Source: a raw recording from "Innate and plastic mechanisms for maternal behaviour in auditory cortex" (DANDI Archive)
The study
Virgin female mice can learn to retrieve isolated pups while co-housed with a mother and litter. The authors imaged calcium in excitatory or inhibitory neurons of the auditory cortex of female mice during pure tones, pup calls and tempo-morphed calls, to ask how much of the cortex's sensitivity to pup calls is innate and how experience with pups and oxytocin shape it.

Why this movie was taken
It is one of many recordings, made to compare sound responses before and after co-housing. This female (C57BL/6) was imaged 24 h after she first retrieved pups, while half-octave-step pure tones were played; sound times are not stored. Two-photon imaging in vivo of a calcium indicator (name not recorded) in inhibitory neurons; a cell brightens as calcium rises with firing. One grey panel, 228 frames, about 3.9 per second, 0 to 58.11 s, excerpted from raw frames 83-316 of 910. Each frame is a running mean of 7 (1.8 s) with spatial smoothing, so fast events are blurred in time; remaining flickering grain is photon noise. Motion and bleaching are not corrected. Contrast is fixed; scale is not recorded; the picture may be rotated or mirrored.

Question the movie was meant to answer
Do inhibitory neurons in this field change brightness during the tone session, and if so which cells, when and how strongly?

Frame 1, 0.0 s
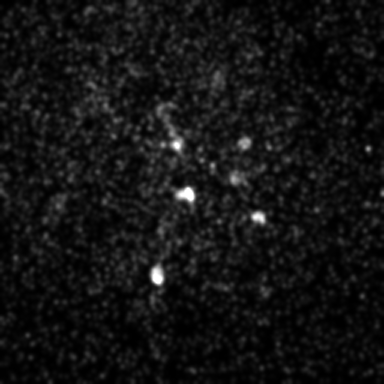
Inhibitory interneurons of the auditory cortex, the sparse GABA-releasing minority, are the only cells carrying the calcium indicator here, so isolated bodies stand out from unlabelled excitatory neurons and neuropil. In other work, thalamic and local excitatory input during a tone makes such cells spike, voltage-gated channels admit calcium, and the released GABA sharpens and limits the responses of neighbouring pyramidal cells. Calcium is then pumped out over hundreds of milliseconds or more, so brightness is a slow readout of firing. The experiment asks which of these cells tones recruit in a female who began retrieving pups a day earlier, when maternal experience may have altered cortical inhibition.

At the start, four cells are bright: a central one with a stubby extension that is probably a proximal dendrite, an oval one below it, a compact one to its right, and one above it that continues into a thin, curving process. Two rounder bodies between the upper and right cells are much dimmer, and most of the field stays near the noise. One frame cannot separate ongoing firing from strong indicator expression, high resting calcium or better focus, so these are baselines; only later change can show activity.

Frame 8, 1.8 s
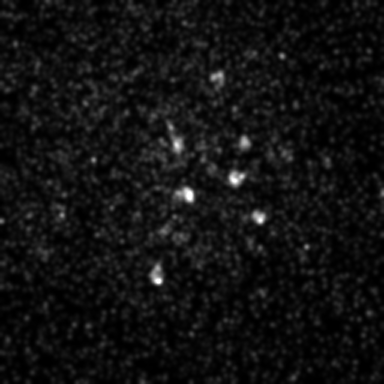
Calcium has probably risen in one interneuron while falling in another. The dim cell lying between the central and right cells brightens steadily from the start and doubles by 1.5 s to rival its neighbours; I will call it the notched cell, for a darker gap in its outline. The faint cell at the top of the group doubles too, though from a level so low that photon noise could make part of that rise. If this is firing, a tone or spontaneous input has recruited the two; the 1.8 s averaging turns even an abrupt onset into such a ramp.

Meanwhile the lowest cell loses about a third of its signal, the central cell's extension fades, and the labelled neuropil between the cells dims slightly. Those declines could be calcium clearing after activity that preceded the first frame. The cells stay in place to within a pixel, and with so few photons per cell a changing outline or a faint process is expected without any tissue movement. The right cell and the upper dim body change little beyond that noise.

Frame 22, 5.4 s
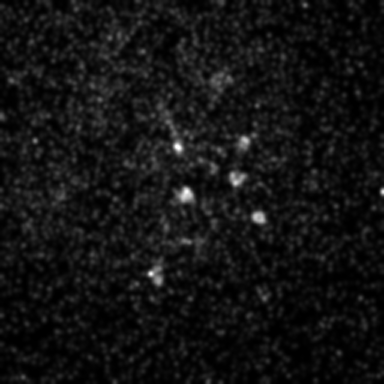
Two interneurons probably clear calcium here while the central cell stays high, so nothing recruits the whole group. The lowest cell continues to dim, to about half its starting brightness, and the notched cell falls steadily from its 1.5 s peak by some 40%. A decline over several seconds in both, with no matching loss in the right cell, is what extrusion and unbinding from the indicator would produce as firing slows, and it rules out bleaching as the common cause.

The central cell brightens modestly around 3.1-3.6 s and then declines by 4.9 s, and the upper cell's body dims to a minimum near 3.6 s before partly recovering. Each of these swings is only slightly larger than photon noise, so mutual inhibition between the two cells is possible but not shown. In two other tone recordings of this study the field brightens every 5.1 s, at a fixed point in the raw frame count; if the same schedule holds here, a tone fell near 3.6 s, and it evoked at most a weak response.

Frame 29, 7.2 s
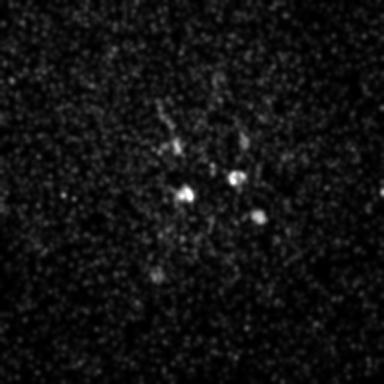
Two neighbouring interneurons, the central and notched cells, probably gain calcium together while others lose signal, so any recruitment is selective. The notched cell reverses its decline and climbs by about 70% between 5.4 and 7.2 s, well beyond photon noise. The central cell rises over the same period by about a third. Shared excitatory input, from a tone or from ongoing cortical activity, could drive both; the rise falls between the probable tone times of about 3.6 and 8.7 s, so ongoing activity is the more natural source.

The upper cell peaks near 6.1 s and then dims, the body above the notched cell weakens, and the lowest cell continues its long decline. Calcium clearance could explain these, although the first two falls are small. The lowest cell's small bright spot vanishes between 6.9 and 7.2 s, too abruptly for calcium extrusion under this averaging; a brief bright sample leaving the averaging window is likelier. Ring-like and arched outlines are within what sparse photons produce and need no change of depth. The right cell remains steady.

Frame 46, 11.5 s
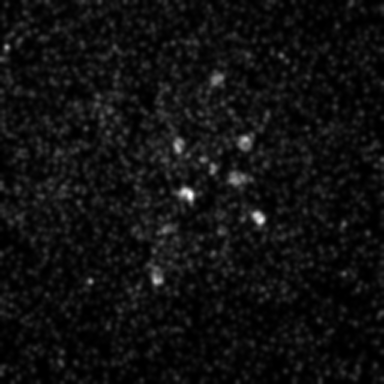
The two interneurons that brightened together lose signal together too, with slightly different timing, so a shared input to both remains possible. The notched cell holds until about 8.7 s, then falls over roughly three seconds to about half its peak. The central cell peaks near 8.2 s, stays high until about 9.5 s, and then declines by a third. If these are calcium decays, firing lasted a little longer in the central cell, with extrusion following in each.

A tone was probably due near 8.7 s, on the schedule seen in other recordings, yet the labelled neuropil and most cells show little that stands out from photon noise, so this tone, if it came, recruited few cells here. The body above the notched cell and the top cell slowly regain signal, and the lowest and right cells brighten modestly; these changes are gradual and small. The lowest cell has now fallen from one of the brightest to among the dimmest, probably because its earlier activity has ended. No abrupt, group-wide response is evident.

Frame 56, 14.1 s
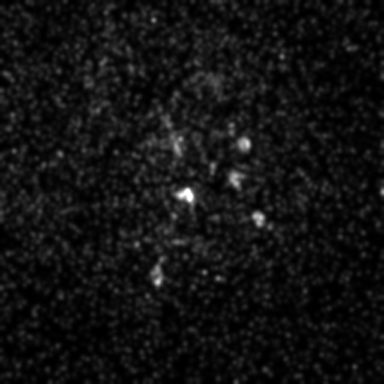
The interneurons and the neuropil around them probably begin a shared calcium rise at the end of this interval. After a general low at 12.3-13.1 s, the central cell climbs from about 13.3 s to its brightest of the interval at 14.1 s, the notched cell turns up from its low near 12.3 s, and the upper cell starts to recover from its dimmest point. The labelled neuropil, where interneuron dendrites and axons mix, reaches its minimum near 13 s and then brightens too.

This is the second joint rise of the central and notched cells. It also begins close to 13.8 s, when a tone would fall if tones come every 5.1 s as other recordings of this study suggest; averaging makes any onset start to show up to 0.8 s early. A tone-driven volley through thalamic and local excitatory input is therefore a good candidate, although sound times are not stored. The thin process below the central cell is too faint to separate from photon noise, and the right cell dims slightly, so recruitment is not uniform.

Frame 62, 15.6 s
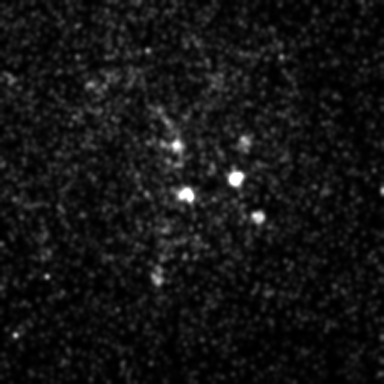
The notched interneuron probably fires a strong bout as part of a wider recruitment, the clearest candidate for a tone response so far. It climbs from about 13.8 s to nearly triple its brightness by 15.6 s, when its body becomes a filled, saturated disc. The ramp lasts about as long as the 1.8 s averaging window, so the calcium entry may have been nearly instantaneous, at around 14.6 s.

The central cell reached half its rise about half a second earlier and is now near its maximum, the upper cell gathers into a bright spot at more than twice its low, and the labelled neuropil peaks at 15.4 s. Such a spread fits excitatory input arriving broadly, soon after the tone expected near 13.8 s, with the notched cell joining slightly later or firing longer. The right cell also gains somewhat, while the body above the notched cell and the lowest cell do not. The cells hold their positions, so calcium explains these gains better than tissue movement. Whether a tone caused them cannot be proved without stored sound times.

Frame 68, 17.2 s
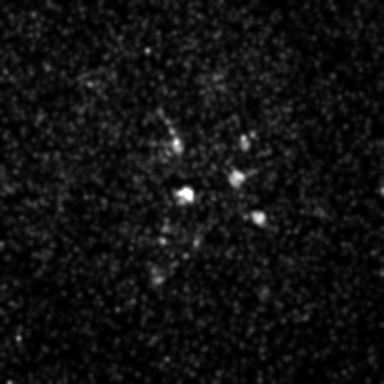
The notched interneuron is probably clearing calcium after its strong bout. It stays saturated until about 16.1 s, then dims over roughly a second to a grainy, mid-bright body by 17.2 s. Extrusion and buffering could produce this fall once firing slows, though the 1.8 s averaging shapes its apparent speed. The neuropil has already fallen most of the way back by 16.9 s, as expected if the shared input was brief.

The central cell stays near saturation and the upper cell is at its brightest so far, so the cells again part ways after a shared high; longer firing or slower calcium removal in those two could account for it. A short process, probably a dendrite, appears beside the notched cell from about 16.6 s, but such faint structures hover at the photon limit and do not show that the plane has shifted. The cells do not move sideways and their brightness changes run in different directions, so firing remains the better reading of the notched cell's rise and fall. The right cell is steady and the lowest weakens slightly.

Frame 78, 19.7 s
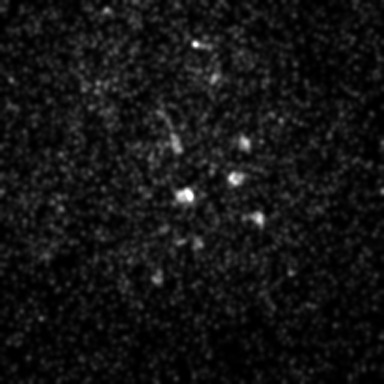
The earlier activity is still draining away in most interneurons when a new, local event begins. The central cell loses about a fifth of its signal by 18.4 s, and the notched cell settles at a middle level rather than returning to its low. The upper cell's compact spot fades after about 17.9 s, and the neuropil sinks to a minimum near 18.2 s. Calcium clearance after the shared rise near 15 s explains all of these.

From about 18.4 s the labelled neuropil climbs again, and from 19.2 s a bright spot with a short tail emerges near the top of the field, where there was almost no signal before. It is probably a neurite or the edge of a cell gaining calcium. Both rises begin close to 18.9 s, one 5.1 s step after the tone expected near 13.8 s, so a new tone is a plausible trigger that here recruits neuropil and one small structure more than the bright somata. The right cell's short extension and the upper cell's changing process are too faint to tell activity from photon noise, and neither shows movement.

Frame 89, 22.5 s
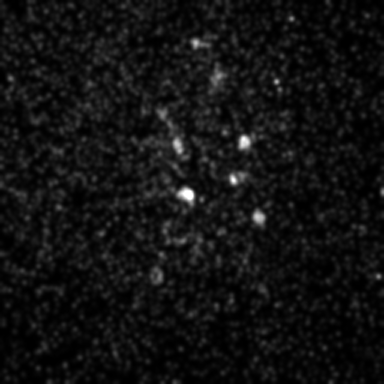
The interneuron above the notched cell probably gains calcium here, one of the two clearest responses in this interval. Its dim, ragged body brightens from about 20.2 s to a compact, near-saturated peak at 21.2 s, then holds slightly lower to 22.5 s. A sustained bout of spiking could produce that plateau. The other riser is the bright spot near the top of the field, which peaks near 20.9 s and is fading by 22.5 s. The neuropil, which crested near 20 s, is also falling, so these two may be the later part of activity that began near 19 s.

The notched cell goes the other way, losing about a third of its signal by 21.5 s. Inhibition between the two cells is possible, since interneurons contact one another, but calcium clearance after its earlier bout is simpler. The central cell rises only slightly and stays bright; the right and lowest cells change within photon noise. The upper cell dims near 21 s while its process shows a faint second branch. Recruitment remains confined to single cells.

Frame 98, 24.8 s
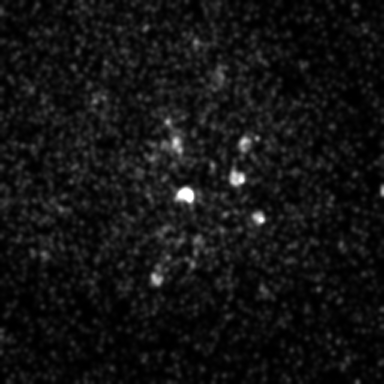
Three interneurons, the central, notched and lowest cells, probably begin to gain calcium together late in this interval, as the labelled neuropil brightens around them. The central cell leads: it varies little until about 23.8 s, then jumps by a third to a saturated arch by 24.6 s, the brightest it has been. The notched cell starts to climb at about 24.1 s and is still rising at the end, while the lowest cell gains more gradually. Common excitatory drive, stretched by averaging, could do this.

The timing suits a tone: one would fall near 24.1 s on the 5.1 s schedule, two steps after the tone that probably preceded the rise near 15 s. The order is also the same as then, with the central cell ahead of the notched one. The right cell does not join. The body above the notched cell falls by a third from its earlier peak, perhaps clearing calcium after its plateau, and the upper cell brightens to about 23.8 s and then dips. Tissue movement is not needed to explain these changes.

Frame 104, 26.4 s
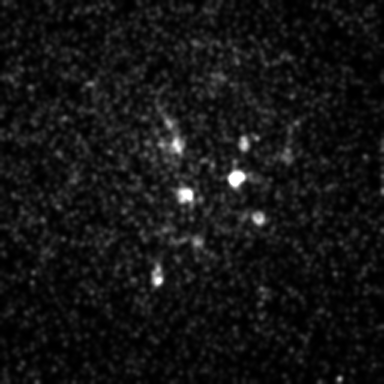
The notched interneuron probably fires a second strong bout, within the broadest recruitment so far. It fills from a notched rim into a saturated disc by 25.6 s and peaks at about 26.1 s, more than double its level two seconds earlier. The whole climb takes about 1.8 s, the length of the averaging window, so a sudden calcium entry near 25 s would look the same.

Other cells follow in sequence rather than staying out. The central cell peaked first, at about 25.1 s, and is declining by 26.4 s. The lowest cell doubles by 25.9 s, with a second lobe above it that may be a proximal dendrite, and the upper cell brightens sharply from 25.3 s and regains its process. The neuropil crests near 26 s, and the body above the notched cell and the right cell gain a little. This repeats the central-then-notched order of the rise near 15 s. A tone expected near 24.1 s could have started it through shared excitatory input, with cells differing in latency, tuning or duration of firing; spontaneous network activity is the alternative.

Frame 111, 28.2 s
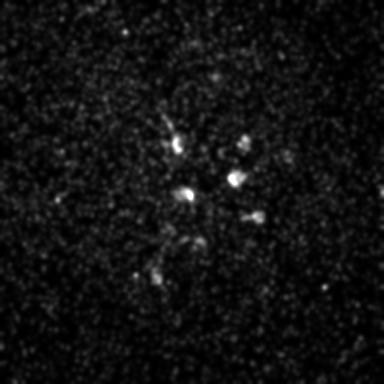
The notched interneuron is probably starting to clear calcium after its second bout. It declines slowly from its peak near 26.1 s and stays saturated in part until about 27.6 s, then loses signal on one side, leaving a bright lobe by 28.2 s. Its plateau of roughly two seconds is close to the 1.8 s averaging window, so the calcium rise itself could have been much briefer.

The shared activity is ending at different rates in different cells. The lowest cell drops by almost half between 26.9 and 27.9 s, far faster than the notched cell, the central cell slips a little further, and the neuropil fades steadily. The upper cell instead stays near its highest, with its process intact, which suggests longer firing or slower calcium removal. Differences in calcium buffering between interneurons would produce such unequal decays after a common input. The right cell dims slightly, within photon noise, while a short process, probably a dendrite, becomes visible beside it from 26.6 s; local dendritic calcium is possible. No new group-wide rise follows.

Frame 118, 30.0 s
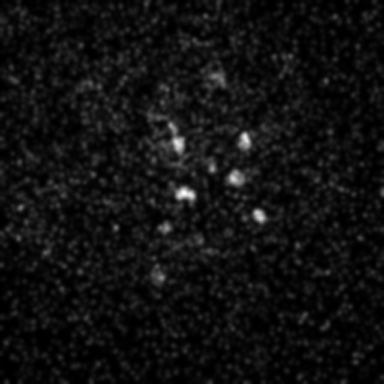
The interneurons continue to clear calcium together after the broad recruitment near 25-26 s. The notched cell's bright lobe fades steadily, leaving a grainy, mid-bright body by 30.0 s at less than half its peak. The whole fall since about 27.6 s has taken over two seconds, slightly longer than the averaging window alone would impose on an abrupt stop, so gradual extrusion and unbinding from the indicator are plausible.

The central cell keeps an arched, fairly bright body but also loses signal, to about two thirds of its 25 s peak. The upper cell dims, and the lowest cell and the neuropil stay low. A tone would be due near 29.2 s if tones come every 5.1 s, yet neither the neuropil nor any of the bright cells rises clearly then. A tone of a frequency outside these cells' tuning could pass so quietly, or the schedule may not hold here. The body above the notched cell and the right cell brighten slightly by 29.4-30.0 s, within photon noise. No group-wide response is evident.

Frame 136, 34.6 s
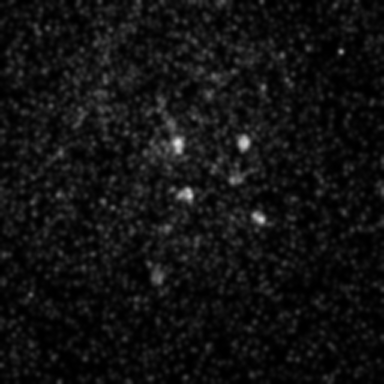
The notched interneuron keeps losing signal and is barely visible by about 33.0 s, so its fall since 27.6 s has lasted more than five seconds. That is slow for simple calcium clearance after one brief bout, so firing that tapers off fits better; a slow loss of this one cell from the focal plane cannot be excluded. By 34.6 s only a faint body returns, with a thin process that is probably a dendrite.

The central cell is quieter as well. It recovers briefly near 32 s but sinks by 34.6 s to about the lowest level it has shown, less than half its 25 s peak. The lowest cell brightens around 31.5-32.3 s and the top cell is clear from 30.5 to 33 s; both then dim, perhaps because a modest shared excitation waned. The body above the notched cell stays bright, peaking near 31.8 s, and the right cell holds, so bleaching cannot explain the losses. The upper cell's spiky outline near 33.0 s may include short dendrites but is within photon noise. No abrupt, group-wide response is evident.

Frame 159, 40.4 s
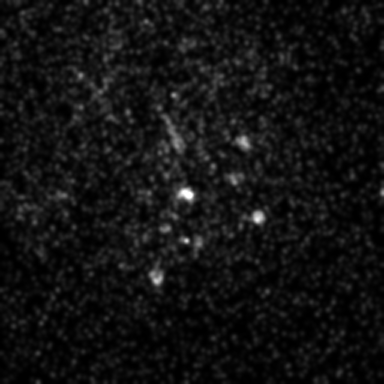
Two small waves of recruitment probably pass through these interneurons, each involving different cells. In the first, the upper cell and the body above the notched cell climb after 34 s, peaking near 35.3 and 35.8 s, while the neuropil brightens with them. In the second, the central cell rises by half from about 37.6 s, becoming a saturated arch by 40.4 s, and the lowest cell and neuropil also gain from about 38.4-39 s.

Both waves lie near moments when a tone is expected, about 34.3 and 39.4 s on the 5.1 s schedule, although the central cell's slow climb begins slightly too early for averaging alone to explain. Different tone frequencies recruiting different cells would look like this, but so would ongoing network activity. The notched cell stays dim throughout, so it no longer shares the central cell's drive as it did near 15 and 25 s.

Between the waves the body above the notched cell drops sharply, and the upper cell's body fades until it is hardly brighter than its process. Clearance after the first wave is sufficient. The right cell varies within photon noise.

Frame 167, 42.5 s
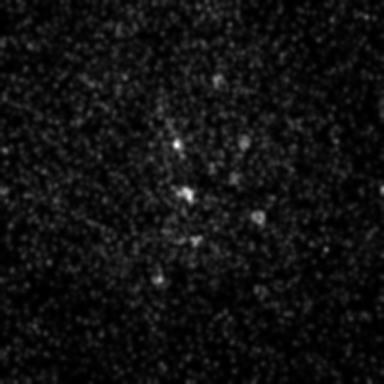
The central, lowest and right interneurons probably clear calcium together after the rise near 40 s. The central cell stays near its peak until about 41.5 s and then dims to a smaller, irregular body by 42.5 s. The lowest cell loses more than half its signal between 40.4 and 42.2 s, and the right cell drops by about a third, passing from a filled disc to a dimmer body. The neuropil falls with them. Extrusion and buffering after a bout of shared excitation could explain this, with no need for the tissue to move; the ring-like look of the right cell is what few photons give in a dim soma.

The body above the notched cell weakens too, and the notched cell stays dim. Against this trend, the upper cell recovers from its low near 41.5 s into a compact spot, probably through renewed firing of its own, and the top cell becomes faintly visible again. Below the central cell a small forked structure, probably a neurite, brightens. Recruitment is still not group-wide, but the decline is shared by several cells.

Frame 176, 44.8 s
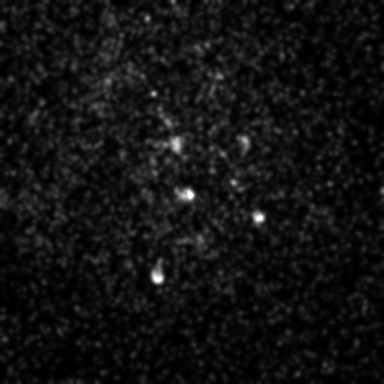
The lowest and right interneurons probably gain calcium together here, with the central and upper cells and the neuropil rising more modestly alongside. The lowest cell changes most: it climbs from about 42.5 s, steeply after 43.5 s, and is saturated by 44.8 s at more than double its earlier level. The right cell, so far among the steadiest, brightens by about half and nears saturation. The central cell recovers mainly on one side, so the clearing after 41.5 s was brief.

A common excitatory volley, stretched by averaging into such a ramp, would explain gains in several cells at once. A tone is expected near 44.5 s, one 5.1 s step after the one expected during the previous rise, and the neuropil is half risen at that moment, so a tone is a fair candidate. The lowest cell's early start suggests that ongoing activity contributed as well. Its process, probably a dendrite, brightens with its body, as calcium entering both would make it. The body above the notched cell stays low and the notched cell shows only a small spot, so the response, if real, is partial.

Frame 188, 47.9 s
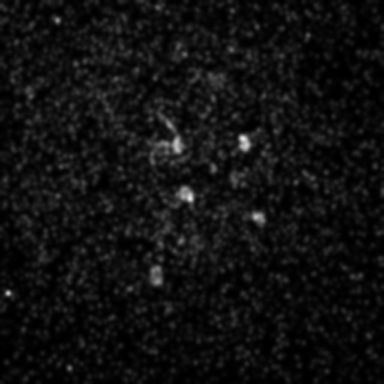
The lowest, right and central interneurons probably clear calcium after their joint rise, while one neighbour turns on. The lowest cell peaks near 45.8 s, then loses half its signal by 47.6 s; the right cell peaks near 46 s and falls by more than a third. The central cell holds until about 46.8 s before dimming into an arch, and the neuropil declines from its crest at 45.8 s. A shared volley followed by clearance at different rates would do this, and all of the losers stay in register, so a moving optical section is not required.

The lowest cell's process, probably a dendrite, remains visible to 46.8-47.4 s as its body dims, which could reflect dendritic calcium lingering or merely photon noise in so thin a structure.

The body above the notched cell does the opposite. It doubles from about 46.3 s to a bright, two-lobed soma near 47.9 s, probably firing on its own or after release from inhibition. The upper cell falls a little while its process sharpens, with a second, curved branch by 47.9 s. The notched cell stays near its minimum.

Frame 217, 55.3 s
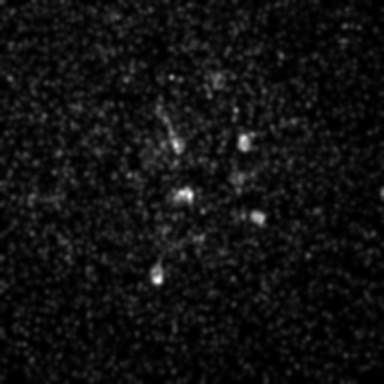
The interneurons probably make three separate calcium rises in this interval. First the central and right cells gain together, repeating their pairing near 45 s. The right cell nearly doubles between 49.2 and 51.2 s and the central cell follows to a peak near 52.0 s; the right cell then falls by half by 53.5 s while the central one declines less. Shared excitatory input with unequal clearance could explain this, and a tone is expected near 49.7 s.

Next the top cell, almost invisible at 51 s, climbs to its brightest of the movie so far by about 53.3 s, the largest relative change here. Its rise starts as the central cell crests, so it is not part of the same volley; separate input or release from inhibition is possible.

From about 53.8 s the lowest cell doubles, chiefly at one end and with its process, probably a dendrite, reappearing. The right cell and the body above the notched cell climb beside it, and the central cell turns up last. These rises flank 54.8 s, another expected tone time. The notched cell stays dim, so recruitment remains selective.

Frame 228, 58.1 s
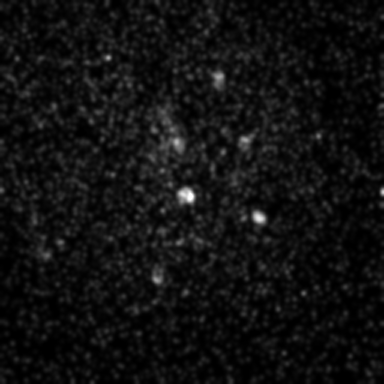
The central and right interneurons probably gain calcium together a third time, after about 45-46 and 51-52 s. The central cell's arch condenses into a compact, saturated body by 56.8 s as the right cell brightens to near saturation by 57.6 s, and both begin to ease by 58.1 s. The peaks are spaced by roughly five to six seconds, close to the 5.1 s at which fields brighten in other tone recordings of this study, and the rise brackets the tone expected near 54.8 s. Repeated tone-driven excitation is therefore a reasonable reading, though shared ongoing activity could also produce it.

The lowest cell stays bright to about 56.3 s, with a thin process, probably its dendrite, curving beneath the central cell, so neurites seen there earlier may belong to it; the cell then loses half its signal by 58.1 s. The body above the notched cell fades by half, the top cell becomes clearer, and the notched cell nearly disappears after a faint rise. A cell at the field's edge brightens. Without stored sound times the link to tones remains an inference, and recruitment remains selective.

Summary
Inhibitory interneurons of the auditory cortex carry the calcium indicator here. In other work, spiking in such cells admits calcium through voltage-gated channels, their GABA shapes pyramidal responses, and calcium clears more slowly than the spikes that raised it. In this movie, about seven cells fluctuated, partly separately and partly together. The central cell stayed among the brightest, with peaks near 8, 16, 25, 40, 46.6, 52 and 56.6 s. The notched cell made the two strongest rises, near 15.6 and 26 s, each following the central cell by about half to one second and each accompanied by brighter neuropil and a brighter upper cell; near 26 s the lowest cell joined too. After 33 s the notched cell was barely detectable and the central cell's average was a quarter lower. The lowest cell fell over the first 8 s, then rose near 26, 46 and 56 s. The right cell varied little beyond photon noise, except for rises with the central cell near 45, 52 and 57 s. The cells kept their positions to about a pixel, and their changing outlines are no larger than photon noise predicts, so tissue movement is not a likely general cause.

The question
The movie answers it partly. Inhibitory neurons do change brightness, selectively. The notched cell nearly quadruples from its low at 12.5 s to 15.6 s, rises more than 2.5-fold between 24.1 and 26.1 s, and later almost vanishes; the central cell changes by up to twofold from a high level, and the lowest roughly doubles or triples in its late rises. Saturation hides peak shape, and the 1.8 s averaging hides true onsets. Sound times are missing, but two other tone recordings of this study, from other mice, brighten every 20 raw frames (5.1 s) at the same point in the frame count. Here the neuropil and right cell show that same rhythm beyond chance, with the central cell weakly in step, and the notched cell's two bouts begin near expected tone times of 13.8 and 24.1 s. A tone contribution is therefore probable but inferred. Several expected tones, as near 8.7 and 29.2 s, evoke little. One session cannot show an effect of pup experience.

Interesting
1. The neuropil brightens close to most expected tone times from 13.8 s on, more consistently than any bright soma. Dendrites and axons of many interneurons may pool responses that single cells give only to preferred tones. Confidence is moderate for the rhythm and low to moderate for the cause; the stored stimulus log, or averaging all 910 frames by tone frequency, would decide.

2. The central cell leads the notched cell in both strong events. The notched cell might receive later excitation, fire longer or be released from inhibition. Confidence is low, because two events were averaged over 1.8 s; unaveraged traces and paired recordings would test the order.

3. The notched cell falls silent after about 33 s while the central and right cells rise together three more times. Tuning, adaptation or a slow loss of focus could explain the silence. The pairing could reflect shared excitation or electrical coupling, which in layer 5 slices links interneurons both within and between firing classes (PMC5511827); in visual cortex, synchrony with the network differs by interneuron subtype (PMC6557841). Confidence is low; subtype labelling, a structural marker and arousal tracking would separate these.

